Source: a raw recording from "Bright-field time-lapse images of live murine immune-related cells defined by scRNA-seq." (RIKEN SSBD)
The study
Single live mouse cells were filmed in bright field (Nikon Ti2-E, 20x objective), then isolated with an automated cell picker and profiled by single-cell RNA sequencing to give cell types. One set covers three cell lines (T cell, leukemia, hematopoietic progenitor); the other covers primary blood CD4+ T, CD8+ T and B cells.

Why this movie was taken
It is one of many recordings in a collection pairing label-free movies with sequencing-defined cell types, and was not chosen for a particular event. It belongs to the three-line mixture (inferred from the file name); which line this cell belongs to is unknown, as is the type of any other cell in view. There is no reporter: grey levels are optical contrast and depend on focus. One focal plane, 30 frames, 1 min apart, 0 to 29 min. The 32 x 32 µm crop appears re-centred on the cell in each frame (inferred), so travel across the dish cannot be read and surrounding objects may shift. Frames were enlarged 4x to 400 x 400 px (0.08 µm per pixel) with fixed contrast; none were dropped or averaged. No treatment is recorded; medium, temperature and substrate are unknown.
Question the movie can be asked: what do the cell's shape, outline, internal texture and immediate surroundings look like, and do they change over 29 min?

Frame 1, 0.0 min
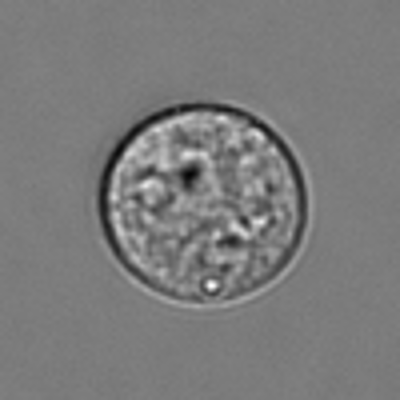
This is a single mouse blood-lineage cell, a T-cell, leukemia or progenitor line, that normally lives in suspension. With no substrate pulling on it, the actin-myosin cortex beneath the plasma membrane and the pressure of the cytoplasm set its shape, and their even balance favours a sphere. Such cells can break that symmetry by locally weakening or contracting the cortex, to bleb, polarise, crawl or divide. The recording asks whether this one does so over 29 minutes, or whether its interior rearranges while its outline holds.

At the start the cell is at rest in shape: nearly circular, about 16 to 17 µm across, with a smooth unbroken rim and no blebs, protrusions, furrow or neighbour. That size exceeds a typical resting blood lymphocyte and suits a growing line, but cannot identify which one. The intact edge and richly textured interior give no sign of lysis or fragmentation, though they do not prove viability.

Inside, refractive differences among organelles make the contrast. A small, highly refractile body near the cell edge is probably a lipid droplet or vesicle. The smoother central area with a dark patch could be nucleus and nucleolus, but the patch's darkness depends on focus, and no nuclear envelope is clearly resolved.

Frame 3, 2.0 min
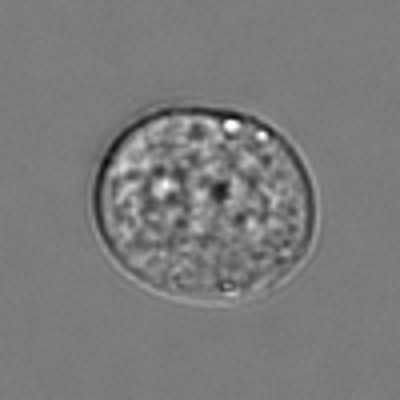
The cell breaks its spherical symmetry, so its cortical tension is probably no longer even all round. It is still round at 1 min, but by 2 min it is an oval about 17.8 by 16 µm, slightly flattened on one flank, and its rim is faint along part of the opposite flank. Local actin-myosin contraction, or a weakened cortex yielding to cytoplasmic pressure, could do this. A tilt or rotation of an already uneven cell could also contribute. Elongation can precede division, but no furrow or chromosome plate is visible.

The interior shifts too. The dark patch travels about 2.7 µm in two steps, passing near the cell centre rather than settling there, and stays compact. That favours a real structure over a passing focus effect, though not specifically a nucleolus. The smoother central area is gone by 1 min and the cytoplasm is evenly grainy, which gives the tentative nucleus no further support. Two refractile bodies, probably droplets or vesicles, come into view beneath the flattened flank as the original one dims to a small ring. Rotation or movement through the focal plane explains this more readily than new droplets forming within a minute.

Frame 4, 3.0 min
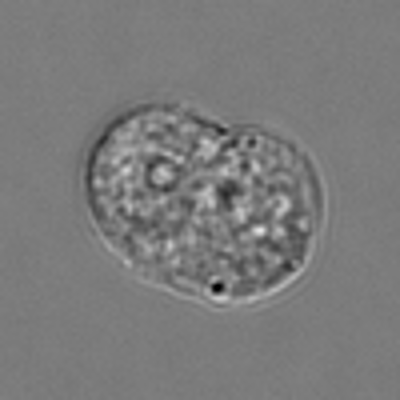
The cell is now being pinched at its middle, most simply by a belt of actin-myosin contracting in the cortex. The flank that flattened at 2 min has folded into a sharp notch, and the opposite flank has gone flat to slightly concave. The cell lengthens to about 20 µm while its waist narrows to about 13 to 14 µm, leaving two broad lobes. Deepening at the same flank favours real contraction over the tilt considered earlier.

Elongation and then a mid-cell furrow within two minutes of a round state fit early cytokinesis, here starting unevenly on one side. A polarising cell with a contractile neck could look similar, and no separated chromosomes are resolved. If this is division, my tentative nucleus and nucleolus reading was probably wrong, because nucleoli normally disassemble in mitosis.

The dark body beneath the flank opposite the notch sits where the first refractile body lay, bright at 0 min and a small ring at 2 min, so it is most simply the same droplet or vesicle reversing contrast as it passes through focus. The rim loses its dark line over the same minute, which agrees. A ring-edged body in one lobe is probably a vesicle or vacuole.

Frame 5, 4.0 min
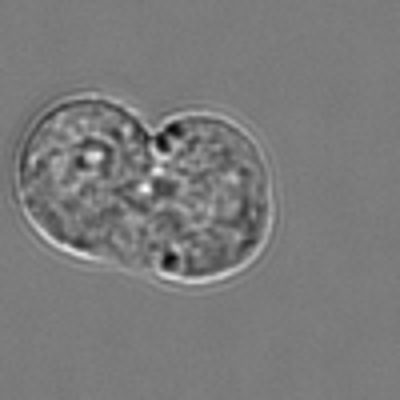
The cell is dividing its volume into two nearly equal lobes, which makes cytokinesis the stronger reading. The notch is deeper and the opposite flank now shows a shallow indentation, so the waist narrows from about 13 to 11 µm while the length stays near 20 to 21 µm. The work is now mainly constriction, presumably by a contractile actin-myosin ring that acts more strongly, or started earlier, on the notched side. Each lobe is rounding toward about 13 µm, the diameter expected if a 16 to 17 µm sphere were halved. A polarising cell would more often leave unequal parts, but separated chromosomes are still not resolved.

Dark droplet-like bodies sit beside the furrow on both flanks, and those at the notch look larger and darker, probably through focus. The central dark patch stays in the furrow plane, its identity unclear. The ring-edged body remains in one lobe without a visible partner, which suits a vacuole better than a daughter nucleus.

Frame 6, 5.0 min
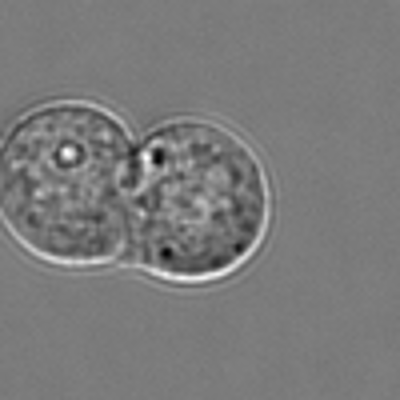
The cell keeps closing its waist and begins to mark off two daughters. The waist narrows from about 11 to 9 to 9.5 µm, while the pair reaches at least 21 to 22 µm (one end meets the crop edge). Near the flank opposite the notch, one lobe's rim now curls inward along the division plane, with a thin strip of cytoplasm still joining the lobes outside it. A curved fold also reaches inward from the notch. Both are probably furrow membrane drawn in by the contractile ring and seen partly above or below focus, so the narrowest neck may be smaller than the outline suggests. The lobes remain nearly matched, at about 12.5 to 13 µm across, further supporting cytokinesis; separation is not complete.

The central dark patch is no longer distinct, perhaps displaced by the furrow or out of focus. The ring-edged body sharpens but stays unpaired, still favouring a vacuole or droplet. Daughter nuclei remain unresolved.

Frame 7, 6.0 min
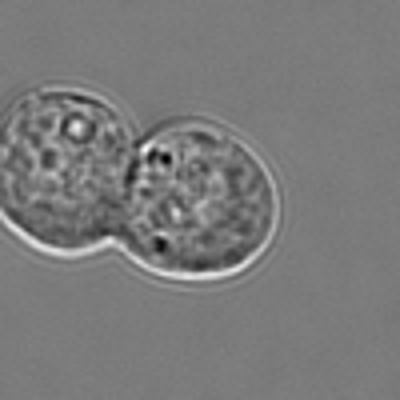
The contractile ring now draws the waist in from both flanks, making the ingression more even. Where a thin strip of cytoplasm bridged the lobes opposite the notch at 5 min, the cell outline now dips in a clear V. The strip has either been pulled inward or rotated out of view. The waist narrows from about 9.4 µm to roughly 8 µm, much the same step as in the minute before, so constriction is still running at a little over 1 µm per minute. That suggests the ring has not yet met strong resistance from whatever lies inside the neck, though tilt makes the true neck uncertain. A compacted central spindle would sit there, but it cannot be seen here.

The curved fold at the notch gives way to a short dark line along the division plane, probably infolded membrane at a different focus. The lobes remain similar, about 12 to 13 µm across, and still joined. The dark droplet-like bodies lie in one lobe and the ring-edged body in the other, so these inclusions are probably being inherited unequally. Daughter nuclei remain unresolved.

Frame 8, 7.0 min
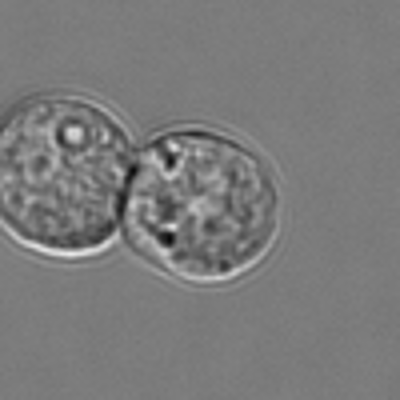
The cell has now partitioned most of its cytoplasm, and a boundary runs between the daughters through the focal plane. The short dark line at 6 min has extended toward the flank opposite the notch, which now shows a sharper cleft, while the outer waist narrows from about 8 to 6.5 µm. The line is probably paired furrow membranes pressed together. If so, the waist now measures contact between daughters more than the cytoplasmic neck, and a thin bridge could remain hidden above or below focus. Complete separation (abscission) cannot be claimed.

The daughter carrying the dark bodies has a pale, smooth shoulder beside the cleft, with its grainy interior set back from the rim. This may be organelle-poor cytoplasm pushed out in a low bleb as cortical tension readjusts, though tilt could contribute. The other daughter stays smoothly rounded and keeps the ring-edged body, consistent with unequal inheritance of these inclusions. No nuclear envelope is resolved in either daughter.

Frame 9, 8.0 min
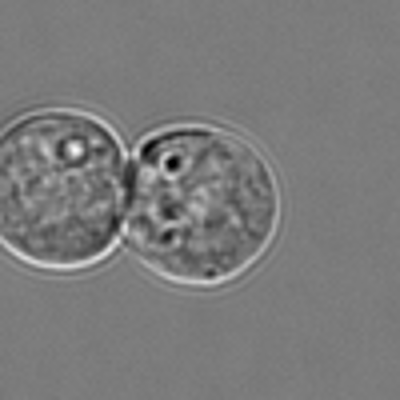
The daughters are rounding up on either side of the division plane, while closure at their outer edges has nearly levelled off, the waist narrowing only from about 6.5 to 6.2 µm. The daughter with the dark bodies broadens from about 12 to nearly 13 µm across, matching its sister. Its pale shoulder now contains grainy cytoplasm out to the rim, as expected if a low bleb had refilled and the cortex had regained even tension, although tilt could also expose that cytoplasm.

On the original notch side, the two rims now meet in a sharp cleft. The dark line between the daughters is broader and fainter and ends short of the opposite cleft, so the furrow membranes probably slant through focus rather than reopening. A cytoplasmic bridge could still be hidden there. A dark crescent beneath the rim near the notch might be another cortical bulge, but the brighter rims suggest a focus change too. The inclusions stay in their respective daughters; no nuclei are resolved.

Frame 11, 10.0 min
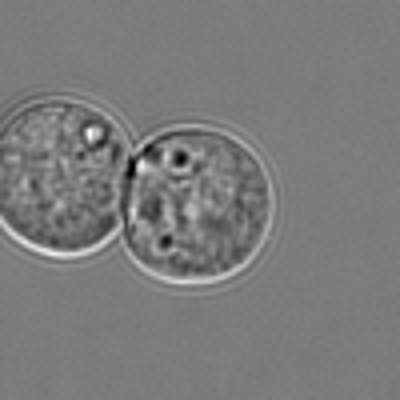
The daughters now share one continuous boundary and settle into two spheres, so this phase is mostly cortical relaxation rather than further pinching. By 9 min the line between them runs from cleft to cleft, which supports the slanted furrow membranes suggested at 8 min over a reopened furrow. Their contact stays about 6 to 7 µm long, probably two membranes pressed together. A narrow midbody bridge could still link the cells out of focus, so abscission remains unproven.

The daughter with the dark bodies loses its straight flank and becomes nearly circular by 10 min, about 12 to 13 µm across, as expected when cortical tension evens out. The dark crescent beneath its rim shrinks, through retraction of a small bulge or a focus change.

The sisters also pivot slightly, and the ring-edged body shifts about 1.5 µm toward the division plane, consistent with its daughter rolling or its cytoplasm moving. The inclusions remain unequally divided, and no nuclei are resolved.

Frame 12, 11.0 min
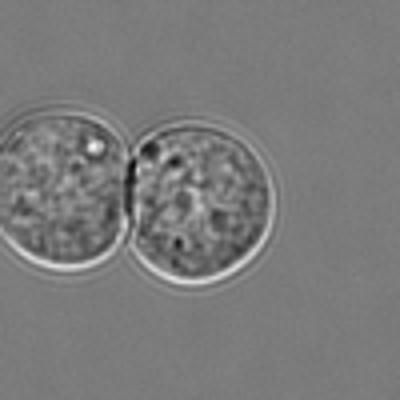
The daughters now press against each other along a flat, straight contact. At 10 min the daughter with the dark bodies bulged slightly toward its sister; by 11 min its side is flattened and the boundary runs nearly straight. Similar pressure and cortical tension in two similar cells would favour this, although the pair may also have turned so the contact is seen more edge-on. The contact still spans about 7 µm from cleft to cleft, so there is no clear further closure. Toward one end the two rims are separately visible, supporting paired membranes, but a midbody bridge could remain out of focus.

The sister with the bright body shifts about 1 µm along the contact, carrying that body with it. In the other daughter, two dark bodies move in opposite directions, as in a small roll in the same sense. The pair therefore probably pivots while adhering or tethered.

The dark crescent now looks like a rounded body about 1.5 µm wide, making a vesicle or droplet likelier than the retracting bulge I suggested. Nuclei remain unresolved.

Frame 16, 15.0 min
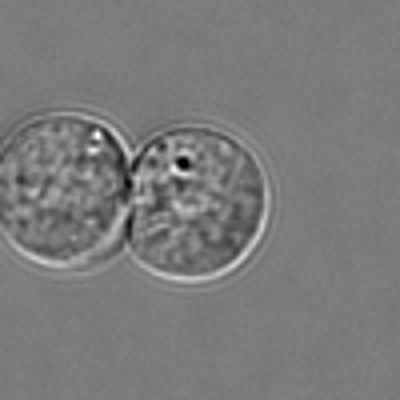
The daughter with the bright body shows a doubled edge beside the contact, which could be a broad, shallow bleb but is not proof of one. Its flank is rounded at 13 min and straighter at 14 min. By 15 min a pale, smooth crescent separates its grainy interior from the outer edge. The bright arc inside the crescent lies about 0.7 µm inward of the earlier rim, while the outermost edge scarcely moves. A plasma membrane parted from a retracting cortex, with organelle-poor cytosol in the gap, could look like this, and dividing cells are known to bleb, though mostly at the poles and to relieve pressure (PMC8065111). This crescent lies next to the contact and does not push the outline outward, so a tilted edge seen partly out of focus is as likely. An overlapping cell edge could also mimic it.

The contact still spans roughly 6 to 7 µm, so closure has stalled at this outline, and abscission remains unproven. The bright body resolves into two spots nearer the rim, more likely two vesicles turning apart than one splitting. In the sister, one dark body sharpens while those farther from it fade, consistent with rolling through focus. Nuclei remain unresolved.

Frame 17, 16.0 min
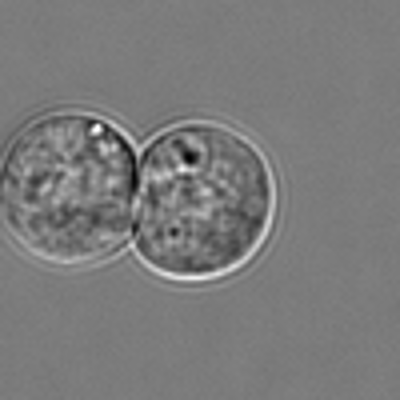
The doubled edge of the daughter with the bright bodies spreads rather than heals. The local crescent beside the contact is gone, but two fainter, parallel edges now run along most of this daughter's flank on that side, and grainy cytoplasm reaches almost to the inner one. The outer edge keeps roughly its earlier curve. Elsewhere a bleb usually takes one to two minutes to be drawn back by a re-formed cortex (PMC4632591), so one that spread sideways along the cortex is conceivable. A change this broad within a minute, without any outward bulge, is more simply the whole daughter tilting or moving through focus, and it weakens the bleb reading.

The contact remains about 7 µm long, so the sisters are still pressed together and abscission is unproven. One bright body sharpens at the rim while dimmer spots lie nearer the contact, and a small dark body appears in the sister. These changes fit rolling through focus better than new vesicles forming. Nuclei remain unresolved.

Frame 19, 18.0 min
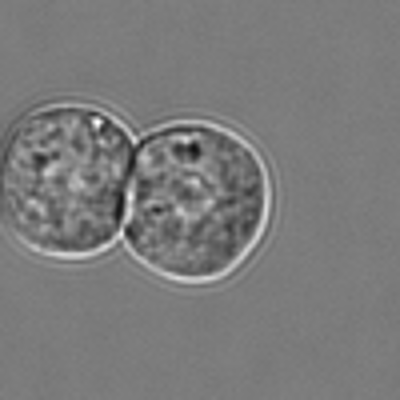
The sisters hold a steady contact while both turn slightly. The boundary bows into the sister with the bright body at 17 min, then becomes straighter and more slanted by 18 min, at about 7 µm throughout. Paired rims are now clearer along half of it, supporting two pressed membranes, but abscission is still unproven. The sister's doubled edge persists at 17 min and is a single bright rim again by 18 min, a return that suits tilt or focus better than a bleb.

The daughter with the dark bodies loses its circular outline slightly: a facet appears on its flank away from the contact by 18 min, only about 0.2 µm off a circle. Raised local cortical tension or rolling could produce it, and a single round T-line cell of the collection varies by as much. Its two sets of dark bodies shift around its centre in the same sense, one by about 2 µm and the other by less than 1 µm. That suggests a roll combined with cytoplasmic movement, while the sister's bright body barely moves. A ring-like texture about 3 µm across now shows near its centre; it is too indistinct to call a re-forming nucleus.

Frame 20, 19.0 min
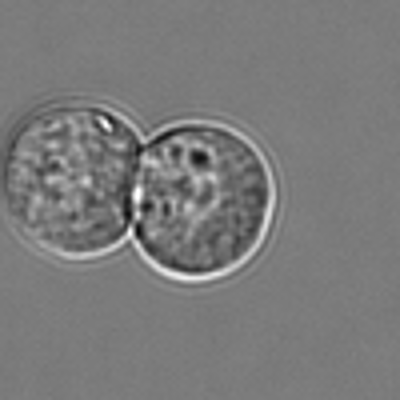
The daughter with the dark bodies is nearly circular again. The slight facet at 18 min has softened by 19 min, so it was a passing contraction or a roll rather than the start of polarised shape. The contact straightens a little and stays near 7 µm, so the sisters neither close further nor pull apart.

A compact bright spot, about 1.5 µm long, now stands out on the contact. It could be a midbody or a small fluid pocket between the membranes, but the brighter rim segment already there at 18 min makes a focus effect equally possible. Abscission remains unproven.

Inside that daughter, two overlapping dark bodies now lie about 2 µm apart and the other set shows two spots, probably vesicles or droplets turning through focus. The ring-like texture opens into a curved streak, weakening any reading of it as a re-forming nucleus. The sister keeps its bright body at the rim, now elongated.

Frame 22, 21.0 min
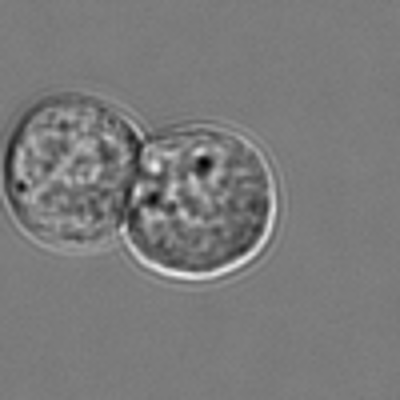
The daughters stay pressed together, but both are turning and the one with the dark bodies shows another slight change of outline. Its flank next to one cleft is still curved at 20 min. By 21 min that flank looks straighter, with a doubled, faint rim, and the cell measures about 12 µm across that way instead of 12.6. Other diameters shrink a little too, so much of this is probably tilt or focus; uneven cortical tension after division could add to it.

The contact remains about 7 µm long. Its bright spot persists at 20 min, favouring a real structure, then dims as another appears about 2.5 µm away inside this daughter. That fits a vesicle or small fluid pocket shifting through focus as well as a midbody, so abscission remains unproven.

The sister loses its bright body from view by 20 min, while a dark one appears about 8 µm away and then lies near the far rim. They may be different vesicles exposed by rolling. A straight streak about 6 µm long now crosses its interior; its identity is unclear.

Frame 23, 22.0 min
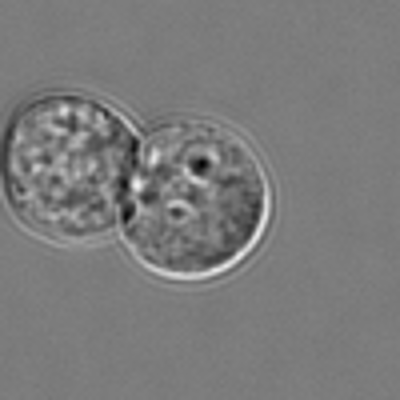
The daughter with the dark bodies keeps its rounded form. The flank that straightened at 21 min seems to curve outward again, and the cell measures about 12.4 µm across that way against 12.0. That is a small change, read from a rim that is now faint and double, so rolling or focus explains it at least as well as a short-lived imbalance in cortical tension. There is no lasting polarity. The sister's flank beside the same cleft looks straight.

The contact stays about 7 to 7.5 µm long, without further closure or separation. A bright spot near its middle is stronger, and a dark, lens-shaped area about 1.5 µm long with a curved pale edge lies near one cleft. This could be a fluid pocket between the membranes or a vesicle just inside; neither feature proves a midbody or abscission.

One dark body in this daughter holds its place, while another fades and a ring-edged one sharpens, as expected of vesicles shifting through focus. The sister's streak disappears, so it was probably not a stable structure.

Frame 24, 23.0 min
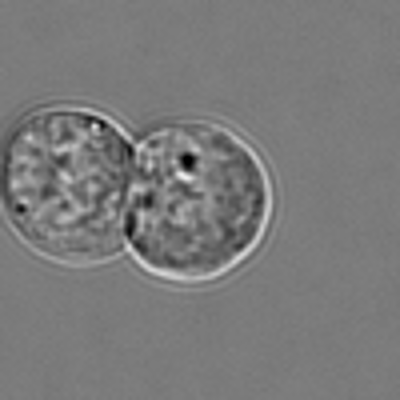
The sisters pivot together by roughly 6 to 10° and stay attached, so whatever holds them, adhesion or a remaining bridge, transmits movement between the cells. The daughter with the bright body slides a little over 1 µm along the contact direction as the boundary turns with it, and the contact stays about 7.5 to 8 µm long. The larger dark body in the other daughter moves about 1 µm in the same rotational sense, more than the turn alone predicts, so rolling or cytoplasmic movement probably adds to it.

The sister's flank beside the cleft, straight at 22 min, is rounded again, and a shallow facet now shows on the free side of the daughter with the dark bodies. Both are small cortical adjustments or changed views. The bright spot on the contact fades, which weakens it as a stable midbody. The dark lens persists but now lies narrow along the boundary, favouring a fluid-filled gap between the membranes over a vesicle. The ring-edged body disappears while a bright spot emerges at the sister's rim, as expected of vesicles moving through focus. Abscission remains unproven.

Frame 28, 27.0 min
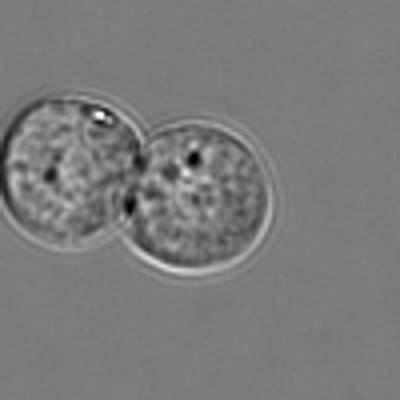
The sisters remain attached for another four minutes while their shared boundary swings back by up to about 10°, undoing the previous turn. The pair is rocking rather than rotating steadily, as two round cells joined along one face would. The contact shortens from about 7.5 µm at 24 min to roughly 6.5 µm at 25 min and stays near that. This remains within the range seen since closure stalled, so flexing or tilt of the pair fits better than renewed constriction. At 26 min the daughter with the dark bodies briefly straightens one flank beside a cleft.

The contact itself is less uniform. By 27 min the dark lens beside one cleft is a compact oval, with a second dark spot near the other cleft. In the 2 to 3 µm between them the boundary is no longer distinct. Fluid pockets at the ends of a pressed contact could look like this, as could membranes around a remaining cytoplasmic bridge or slanting out of focus, so abscission remains unproven.

The sister's bright body stays at the rim. Its dark body at the far rim is gone by 27 min, when one appears nearly 4 µm away and deeper. Rolling could expose a different vesicle. Nuclei remain unresolved.

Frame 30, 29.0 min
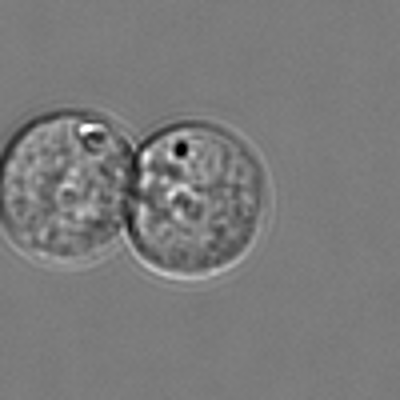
The movie ends with two similar daughters still pressed together, so the cell went from a single sphere to a paired state without visibly finishing separation. The boundary that was indistinct at 27 min closes up again: its dark spots lengthen at 28 min, then merge by 29 min into a nearly continuous line from cleft to cleft. The rim of one daughter fades from bright to faint in the same minute. This favours pressed membranes changing focus over a broad reopening, and weakens the separate fluid pockets I suggested. A short dark streak crosses mid-contact, but cannot be identified as a midbody.

The contact measures about 6 to 6.5 µm, while the sister's flank beside one cleft straightens at 28 min and rounds again by 29 min, another small cortical adjustment or roll. The sister's bright body now has a dark, ring-like side, consistent with one vesicle turning through focus; its deeper dark body disappears.

Rapid furrowing thus gave way to more than 20 minutes of adhesion. That is not unusually long: in one mammalian culture, control cells cut the bridge about 55 min after it formed (PMC10390626). Nuclei remain unresolved.

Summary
A suspended blood-lineage cell sets its shape by balancing cortical actin-myosin tension against cytoplasmic pressure. Here that balance gives way to what is most likely cytokinesis. The cell is a sphere of about 16 to 17 µm at 0 to 1 min and an oval at 2 min. By 3 min it is notched at one flank, presumably by a contractile ring that acts first or more strongly there. The waist then narrows from about 13 µm at 3 min to 8 µm at 6 min, when both flanks are drawn in, and 6.5 µm at 7 min. Closure then stalls almost at once. A boundary spans the pair by 9 min, and the daughters round to about 12 to 13 µm, close to the diameter expected if the parent's volume were halved. Until 29 min they stay pressed along about 6 to 8 µm and rock to and fro, with only slight changes of outline. Their centres draw about 1 µm closer between 8 and 19 min, so they seem to press together rather than part. Chromosomes, daughter nuclei, a midbody and abscission are never resolved, so division is inferred from shape alone.

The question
The movie answers clearly for shape and outline. One smooth sphere (0 min) furrows (3 to 7 min; see 6 min) and becomes two similar, attached daughters (11 and 29 min) that stay nearly circular, with shallow passing facets such as that at 18 min. It answers only partly for texture. Both daughters stay grainy with a few refractile bodies, but rolling and focus cannot be separated from real rearrangement, and nuclei are unresolved. The surroundings change little: no other cell, debris or shed fragment is evident in the crop, and each daughter's lasting neighbour is its sister. The crop follows one daughter and often cuts off the other's edge. The cell line remains unknown.

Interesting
1. The furrow begins on one flank. This could mean an off-centre spindle or uneven ring activation; one-sided ingression is known from developing embryos and tissues, and in the worm zygote it depends on anillin (PMC12013513). I am fairly sure of the asymmetry in this view, less of its cause, since tilt could exaggerate it. Three-dimensional imaging of labelled myosin, membrane and tubulin would test it.

2. The daughters seem to inherit different refractile bodies. Bodies near the furrow go to one daughter and a ring-edged body to the other. Chance partitioning of a few vesicles or droplets could do this. I have low confidence in any difference of kind, because the first body turns from bright to dark between 0 and 3 min as it passes through focus, and a dark body also shows in the other sister from 20 min. Focal stacks with lipid and lysosome dyes, counted over many divisions, would test it.

3. The attached daughters are mechanically quiet. Facets at 18, 21, 23 and 26 min are shallow and brief (the 18 min one is only about 0.2 µm off a circle, no more than in a single round T-line cell of the collection), and the doubled edge at 15 to 17 min never pushes the outline out, so tilt may explain it better than a bleb. By contrast, a leukemia-line cell in the collection repeatedly grows and loses protrusions within half an hour. The daughters may not yet have left their mitotic rounding. I have moderate confidence in the quiet shape, low in the reason. Labelled actin and membrane, with a midbody marker filmed to separation, would test it.

